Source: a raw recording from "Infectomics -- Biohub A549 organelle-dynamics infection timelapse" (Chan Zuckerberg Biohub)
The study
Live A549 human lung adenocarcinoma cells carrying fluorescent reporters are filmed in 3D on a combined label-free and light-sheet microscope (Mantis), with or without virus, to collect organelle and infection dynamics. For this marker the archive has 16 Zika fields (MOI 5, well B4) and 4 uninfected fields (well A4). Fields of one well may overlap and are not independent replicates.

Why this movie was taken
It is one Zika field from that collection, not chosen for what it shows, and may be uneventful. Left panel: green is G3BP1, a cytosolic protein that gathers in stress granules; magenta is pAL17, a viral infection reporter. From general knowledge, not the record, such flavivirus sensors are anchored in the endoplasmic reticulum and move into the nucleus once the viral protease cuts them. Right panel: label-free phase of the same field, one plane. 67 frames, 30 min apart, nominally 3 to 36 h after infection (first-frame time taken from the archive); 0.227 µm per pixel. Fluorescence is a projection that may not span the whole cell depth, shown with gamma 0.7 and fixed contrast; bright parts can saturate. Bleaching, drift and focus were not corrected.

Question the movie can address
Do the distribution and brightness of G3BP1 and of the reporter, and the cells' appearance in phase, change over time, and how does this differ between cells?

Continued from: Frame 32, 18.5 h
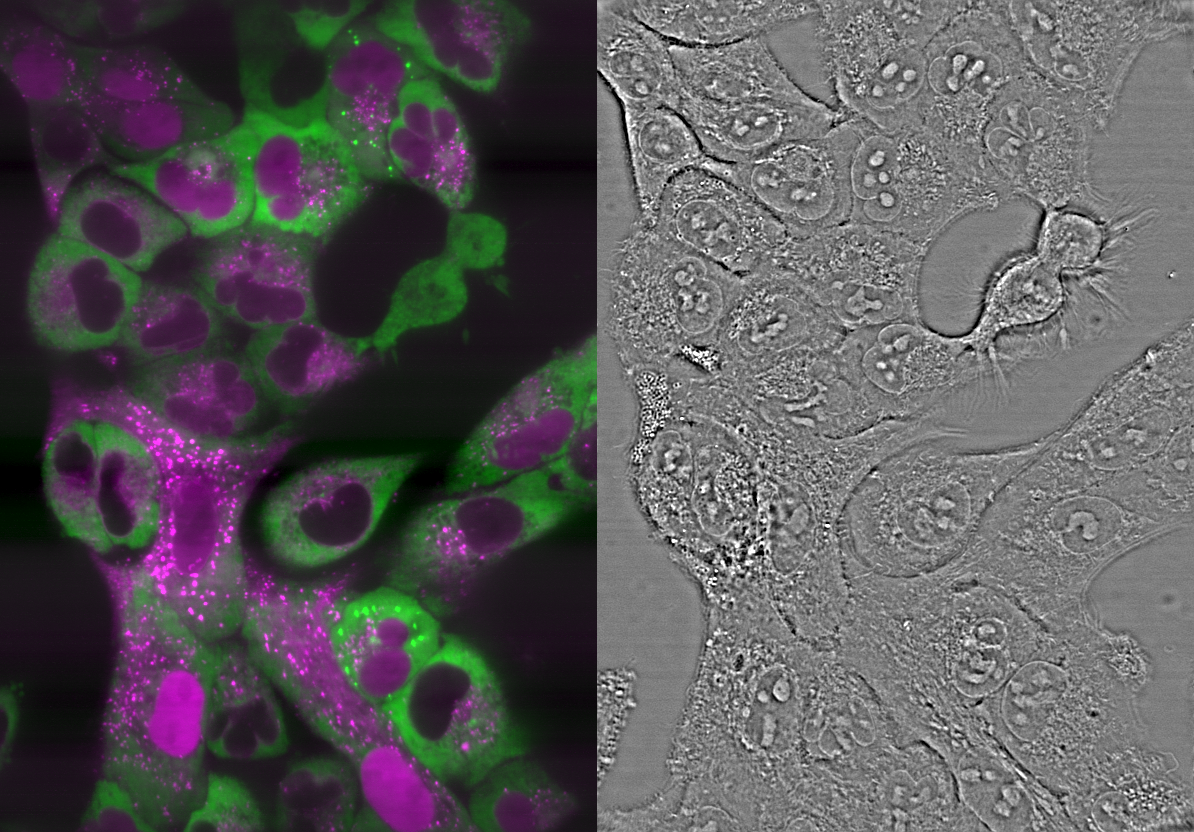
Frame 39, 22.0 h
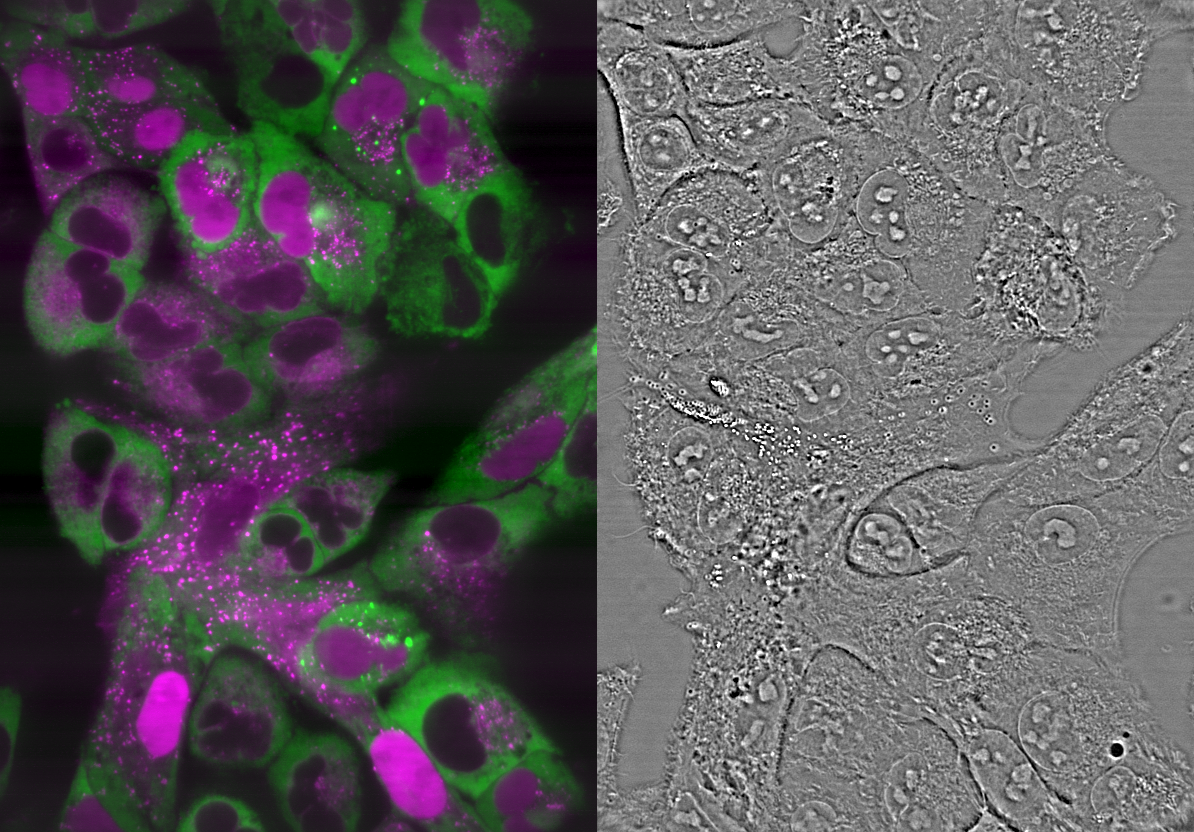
The infection programme now looks most advanced in the upper G3BP1-rich pair. Both nuclei hold strong pAL17, and a compact patch containing G3BP1 sits in each nuclear indentation, brightening in the right cell by 21 to 22 h. The first granule-bearing cell showed a similar patch before its foci, so these may be ER-derived replication sites pressing on the nucleus. In fixed Zika-infected cells G3BP1 colocalises with viral dsRNA (PMC6613768), but without such a marker here that remains a guess. The first cell's foci persist for hours but become fewer and gather at one side of its nucleus, suggesting a sustained, evolving stress response. The nuclei of the two elongated cells brighten further.

The daughters beside the upper gap rebuild nuclei by 19.0 h and spread, but the lower one diverges from 21.0 h: its G3BP1 dims, its margin frays and its cytoplasm turns coarsely granular. Early death with leakage is possible, as is intense ruffling.

The central drop-shaped cell rounds by 19.5 h and has divided by 20.5 h. Its daughters' nuclei are strongly lobed, perhaps from missegregation or uneven envelope re-formation.

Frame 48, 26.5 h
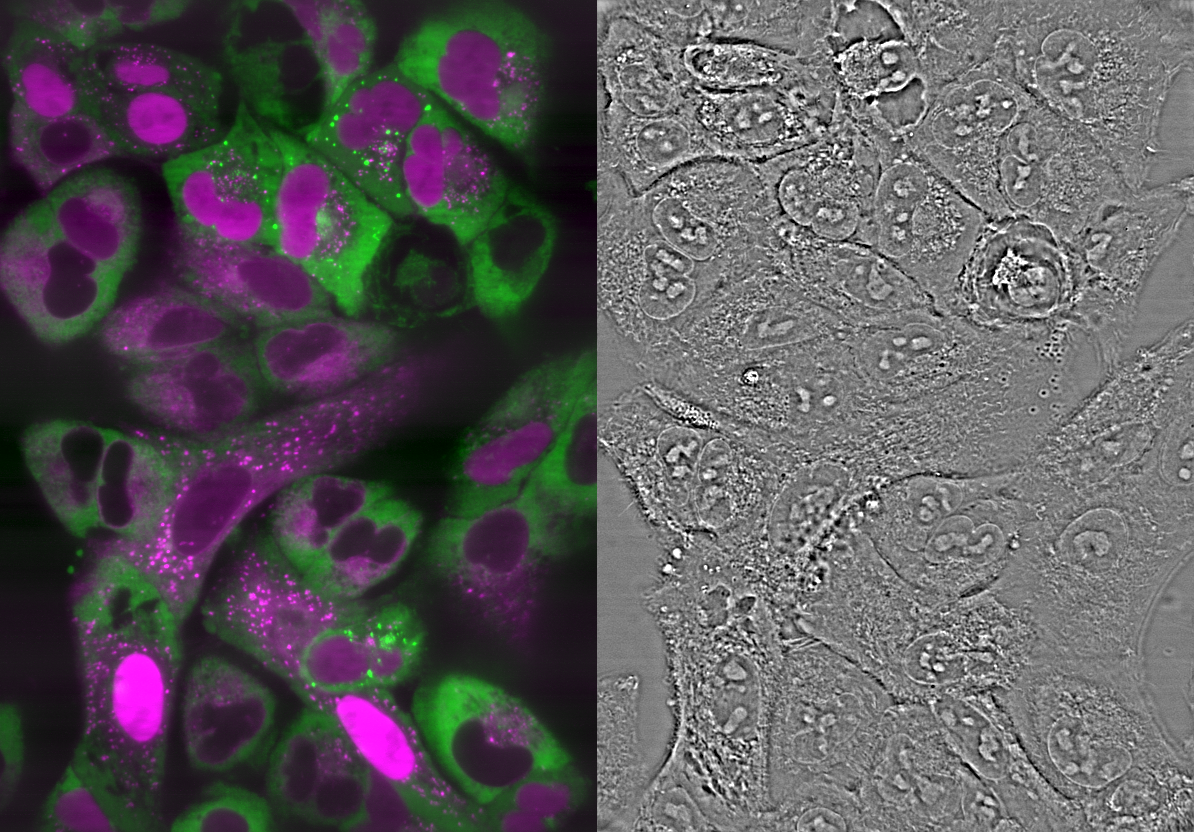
Vacuolation and stress granules now spread among cells already suspected of infection. Both cells of the upper G3BP1-rich pair develop scattered foci from about 24 h, several hours after their nuclei gained pAL17 and a patch formed beside each. The left one also opens G3BP1-excluding vacuoles beside its nucleus at 22.5 to 24.5 h, which have mostly closed by 26.5 h. More lasting spaces appear along the upper-left cells from about 23.5 h and at one end of an elongated bright-nucleus cell by 24.5 h, and a cell at the top dims beside large ones. In other studies Zika swells ER-derived vacuoles (PMC6971992); that is probable here, though fluid gaps beside retracting cells could contribute. The neighbouring pair above gains foci too, while most reporter-poor cells stay diffuse. The bright elongated nuclei still lack obvious granules, so the responses are not tightly coupled.

The frayed daughter rounds and swells. By 23.5 h a large G3BP1-free space separates a thin rim from the cytoplasm around its nucleus, with strands bridging the two. The nucleus still excludes G3BP1 and holds faint pAL17, so its envelope seems intact and extreme vacuolation fits better than leakage. Its reporter is too weak to judge infection.

The granule-filled cell elongates and pulls away, revealing that some puncta I assigned to it belong to a separate neighbour with its own nucleus.

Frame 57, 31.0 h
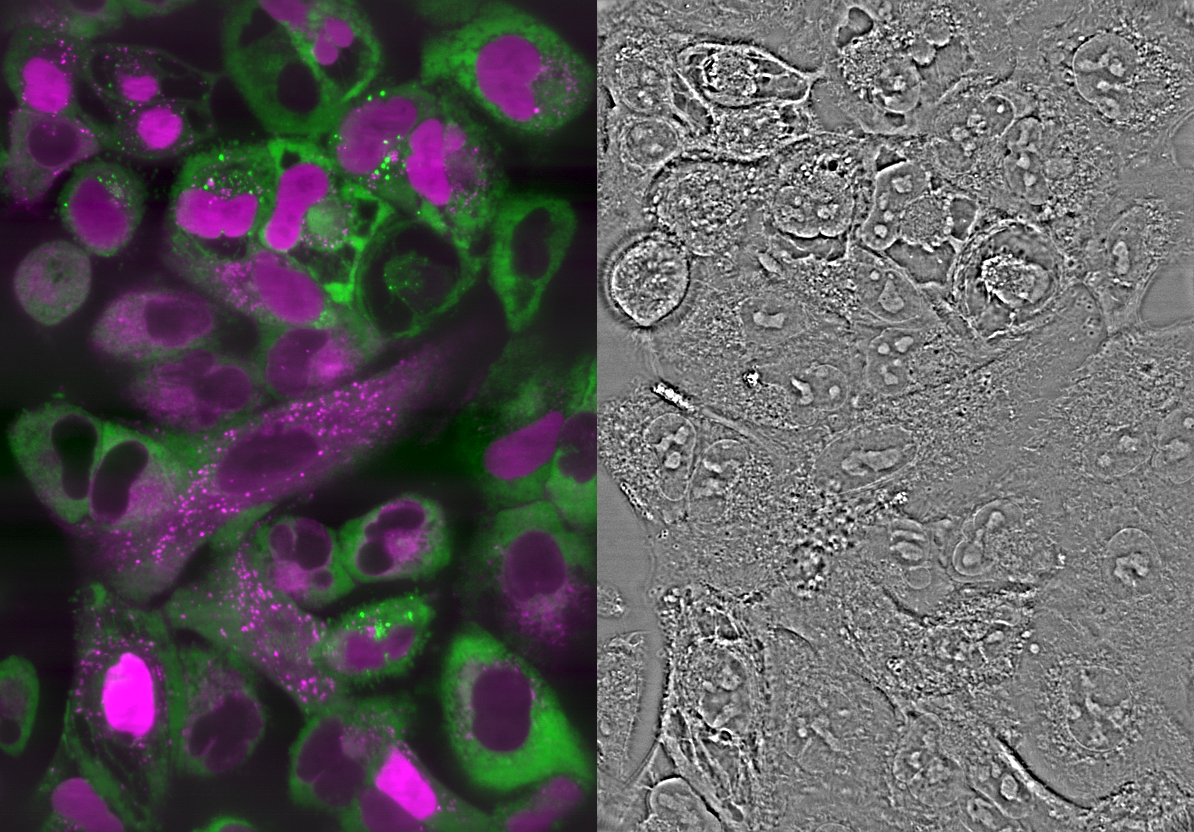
The vacuolation already under way in reporter-positive cells now spreads and persists. In the G3BP1-rich pair, spaces return beside the left cell by 28 h and open around the right one from about 29.5 h; by 31 h G3BP1 remains as bright strands around pAL17-filled nuclei. Similar spaces widen in the elongated cell at lower left and around two upper-left cells whose nuclei have shrunk. In other studies, Zika swells ER-derived vacuoles and causes paraptosis-like death (PMC6971992). Such a process is probable here, since the spaces last for hours, unlike the earlier macropinocytic ones, though fluid-filled gaps between retracting cells could contribute.

Foci persist in the first granule-bearing cell and cluster between the nuclei of the upper neighbours. The two cells at the left edge, above the daughters born at 5 h, take different paths: by 31 h the lower one rounds and loses its nuclear outline, probably entering mitosis, while the upper one's nucleus has roughly doubled its pAL17 signal since 26 h and small foci surround it. A cell just below the G3BP1-rich pair also fills its nucleus. The lobed-nucleus daughters draw apart.

The swollen daughter keeps its thin rim and central body without disintegrating, so swelling has not yet become lysis.

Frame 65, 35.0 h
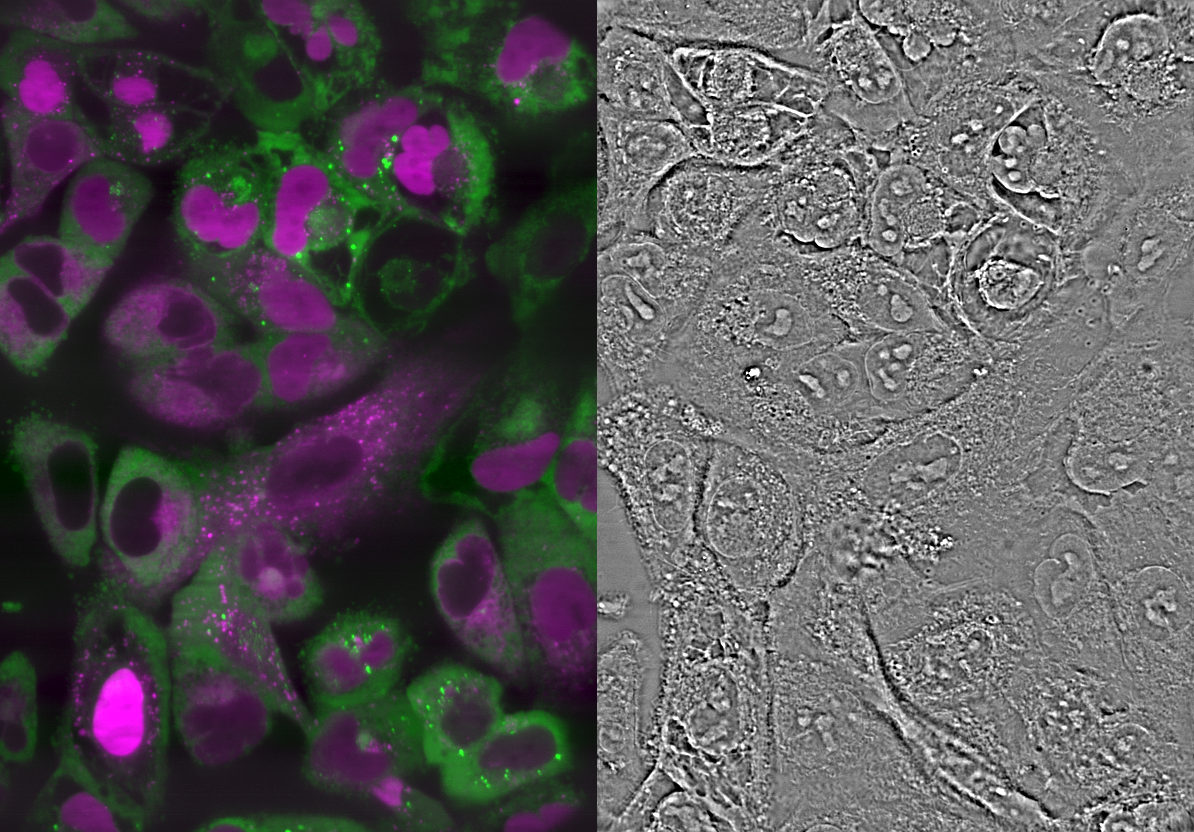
Cell division and the stress response now meet in one lineage. The G3BP1-rich cell at lower right, the dark-nucleus partner of the first granule-bearing cell, loses its nuclear outline by 32.5 h, rounds, and splits into blebbing daughters by 33.5 h. By 34.5 h both have rebuilt nuclei and carry bright G3BP1 foci that the mother lacked. Their nuclei hold only dim pAL17, which weakens the order I proposed of nuclear reporter first, granules later. Infection may have stalled translation as they left mitosis, but division stress alone could also trigger granules. The left-edge cell's daughters, by contrast, re-form nuclei by 33 h and spread with mostly diffuse G3BP1, confirming that its rounding was mitotic.

In the upper vacuolated cluster, G3BP1 strands thin and fade while foci persist, suggesting continued loss or thinning of cytoplasm, though bleaching may add. A neighbouring cell, whose nucleus was already lobed and filled with pAL17, pulls back from a new gap. At the upper right, another pAL17-filled cell draws in around its nucleus from about 32 h, leaving G3BP1 in ragged patches beside it. The lower-edge cell with the bright elongated nucleus narrows, and its nuclear signal shrinks to a small patch, perhaps squeezed or partly hidden by its neighbour.

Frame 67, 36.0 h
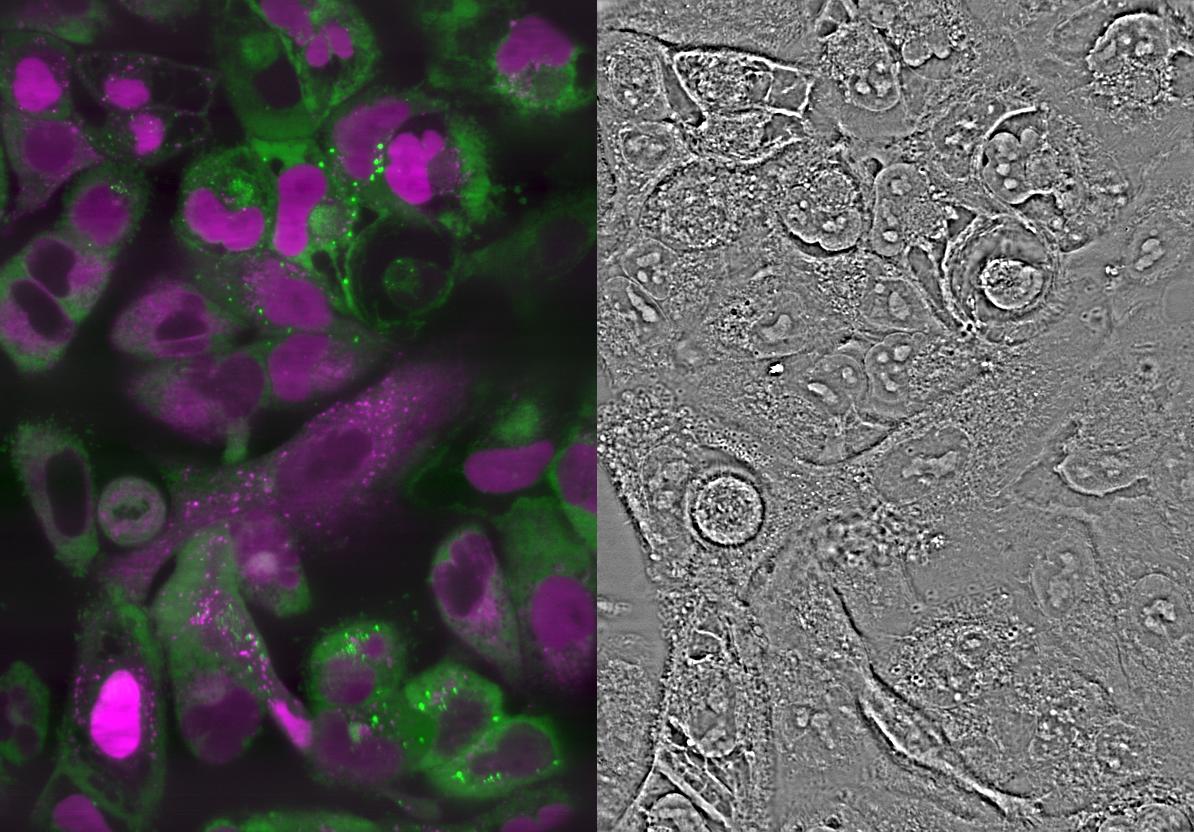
Cells at apparently different stages of infection still behave very differently at the end. One of the two daughters born near the left edge at about 5 h, still with a large reporter-poor nucleus, rounds up within half an hour. By 35.5 h its nuclear border has gone, and an irregular central mass excludes both G3BP1 and pAL17, fitting condensed chromosomes in prometaphase. It has therefore completed an interphase of about 30 h under exposure to virus, while its sister stays flat. It is still rounded and undivided at 36 h, with G3BP1 diffuse, so entering mitosis does not itself trigger foci here.

The recent granule-bearing daughters keep their foci as they spread, more than an hour after rebuilding nuclei. That makes brief division stress less likely, but does not prove infection. The lower-edge elongated cell's bright patch disappears at 35.5 h, then reappears farther up its narrow body, supporting a squeezed, moving or partly covered nucleus rather than loss of reporter.

In the upper cluster, foci persist between pAL17-filled nuclei, and G3BP1-containing droplets appear beyond the lobed cell's fraying margin, probably blebs or retraction remnants. The vacuolated cells have not visibly disintegrated, so their fate remains open.

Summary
Zika translates its genome at the ER, where its protease should cut pAL17 and release it to the nucleus; stalled translation can draw G3BP1 into stress granules. From 3 to 12 h the cells moved, ruffled and divided, with G3BP1 diffuse and pAL17 mostly in cytoplasmic puncta. Dim nuclear signal, also present in uninfected fields and regained after mitosis, probably reflects baseline import. From about 12 to 16 h one elongated cell, the upper G3BP1-rich pair, an upper-left cell and the left cell of a lower pair gained nuclear pAL17; more joined by 17.5 h, and others until about 31 h. G3BP1 foci appeared from about 16.5 h in that lower cell, by 18.5 h in one near the top, from about 24 h in the G3BP1-rich pair, and by 34.5 h in newly divided daughters. From about 23 h several reporter-positive cells opened spaces excluding G3BP1, probably virus-linked vacuoles, and these spread after 28 h. Cells with reporter-poor nuclei kept dividing, one daughter re-entering mitosis about 30 h after its birth. Another daughter swelled around its nucleus from 23 h but had not broken up by 36 h.

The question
Yes, all three change, and unevenly between cells. At 3 and 7 h, nuclei are mostly dim and G3BP1 lacks clear granules. By 17.5 h many nuclei are filled with pAL17; foci and spaces follow in some of those cells, and by 36 h phase shows lasting spaces and retracted margins. The usual order is nuclear reporter, then foci or vacuoles, but the responses do not always coincide: the elongated cells have the brightest nuclei without obvious foci, while the late daughters have foci with dim nuclei. Cells I saw divide had at most dim nuclear reporter. In two uninfected fields filmed the same way, interphase nuclei stayed dim relative to their cytoplasm and bright G3BP1 foci did not increase with time, whereas a second Zika field showed filled nuclei, foci and spaces. This makes virus the likely cause, but without an independent viral marker the status of each cell is inferred. Bleaching, thickness and cell movement also limit brightness comparisons.

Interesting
First, compact G3BP1-containing patches sat in nuclear indentations before foci appeared in the first granule-bearing lower cell and the upper pair. They could be ER-derived replication sites recruiting G3BP1, which colocalises with dsRNA in fixed Zika-infected cells (PMC6613768), or simply crowded cytoplasm. My confidence is low to moderate; staining for dsRNA, NS3 and ER in the same cells would test it.

Second, the daughters born at 33.5 h carried foci by 34.5 h that their mother lacked, and kept them to 36 h. Mitotic exit may expose a translation block already building, although other daughters stayed mostly diffuse. The timing is clear but the cause is not; compare mock-infected divisions, stain eIF2α phosphorylation and poly(A) RNA, and inhibit PKR.

Third, the pale daughter persisted for over ten hours as a central body within a thin rim. The space opened inside the cell within about an hour, with strands still joining rim and centre and the nucleus excluding G3BP1 at first, so extreme vacuolation fits better than engulfment or leakage. Zika is known to cause ER-derived vacuoles (PMC6971992), but its reporter was too weak to show infection. My confidence is moderate; a luminal ER marker, a viability dye and full 3D stacks would test this.

